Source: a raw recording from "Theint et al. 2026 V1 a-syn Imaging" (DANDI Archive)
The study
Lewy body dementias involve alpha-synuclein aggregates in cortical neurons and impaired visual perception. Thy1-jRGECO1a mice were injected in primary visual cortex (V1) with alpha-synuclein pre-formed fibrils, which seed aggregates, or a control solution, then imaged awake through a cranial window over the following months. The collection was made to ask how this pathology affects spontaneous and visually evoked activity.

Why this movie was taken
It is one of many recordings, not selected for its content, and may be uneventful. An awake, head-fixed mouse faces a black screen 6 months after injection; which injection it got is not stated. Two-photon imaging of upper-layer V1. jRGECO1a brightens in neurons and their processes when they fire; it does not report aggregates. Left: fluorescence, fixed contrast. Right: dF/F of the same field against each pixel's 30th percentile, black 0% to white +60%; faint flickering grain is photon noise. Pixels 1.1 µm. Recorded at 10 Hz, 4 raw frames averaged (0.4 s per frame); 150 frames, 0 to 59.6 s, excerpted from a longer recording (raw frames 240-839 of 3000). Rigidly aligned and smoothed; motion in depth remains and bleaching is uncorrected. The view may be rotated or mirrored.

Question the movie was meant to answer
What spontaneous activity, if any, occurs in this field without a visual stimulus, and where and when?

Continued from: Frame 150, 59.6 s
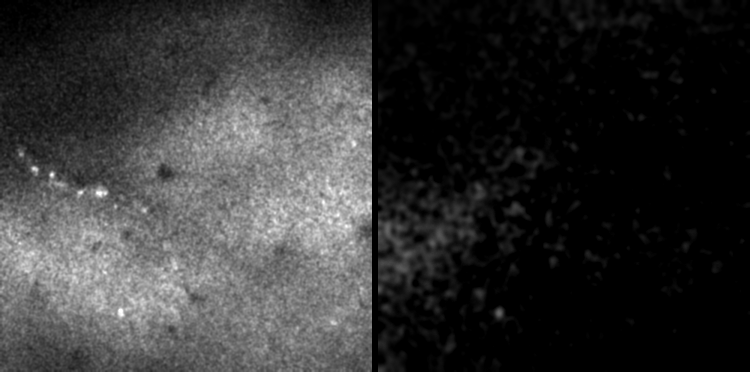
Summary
Neurons in upper-layer V1 carry jRGECO1a, which brightens as spikes or synaptic drive admit calcium into dendrites, axons and cell bodies. Here most signal comes from dense neuropil, so common input should appear as a diffuse rise. The neuropil repeatedly rose weakly, by roughly 5 to 10% above its trend at most, notably at 0.4, 3.2, 6.4, 9.2, 14.8, 18.0, 18.8, 23.6, 29.2, 47.6 and 52.4 s, and usually fell within 0.4 to 1.2 s. In Thy1-jRGECO1a mice the signal halves in about 110 to 180 ms (PMC6181368), so such fast falls are compatible with activity. The tissue slipped sideways by less than about 1 µm between frames and its focus drifted slowly, but the fast rises had no matching change of focus. Under them the labelled neuropil dimmed by about 12% over the minute, and the band beside the dim region by about 21%, through bleaching or drift. Several puncta flared sharply and tailed off, best at 39.2 and 39.6 s and, at one repeating site, at 44.4 and 48.0 s. No cell body fired convincingly.

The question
The movie answers this partly. It shows no strong network event and no convincing cell-body firing, but an absence of somatic activity means little where few cell bodies are in view. Weak shared rises occur throughout the minute on both sides of the beaded row. The 28.8 to 30.0 s rise, with three puncta that peak together and leave short tails, best fits shared activity. At 14.8, 18.0 and 18.8 s the dim region rose in proportion, so those rises may include a brightness change not caused by calcium. Local candidates lie in the far neuropil near the dim region (8.4, 33.2, 35.6 and 38.8 to 40.4 s), at its outer edge (39.6 to 40.8 s), in its far corner (44.4 to 45.2 and 48.0 to 48.8 s) and in the near neuropil (17.2, 22.4, 26.8 and 43.2 s). Their tails and separate timing favour calcium entry over focus. Without behaviour or a second label none is certain, and the movie cannot reveal which injection was given.

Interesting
First, puncta recur at fixed sites. The far-corner punctum makes two similar transients 3.6 s apart, and the process near the dim region flares at least four times. They are probably boutons or dendrites that reactivate, with moderate confidence; re-entry into focus is the rival. Fast volumetric imaging with a calcium-insensitive second label would separate these.

Second, the band beside the dim region mostly follows the rest of the neuropil, but it dims about twice as fast over the minute and at 28.0 to 28.4 s it rises early together with the dim region. Vessel shadow, slow drift or tilt would explain this better than a distinct neural input. Labelling plasma and recording vessel diameter and locomotion would test it.

Third, the shared rises may be common input linked to arousal or movement. In another mouse of this collection, recorded the same way, cell bodies flare clearly and more of the field is active when the shared signal is high, so rises of this size can accompany firing; here that link is weak. Pupil and running records would test it.

Fourth, the beaded row stays recognisable from 0.0 to 59.6 s. Autofluorescent perivascular cells or lysosomal jRGECO1a could explain it, with low to moderate confidence. Spectral imaging, a vessel dye and later lysosome and macrophage staining could identify it.

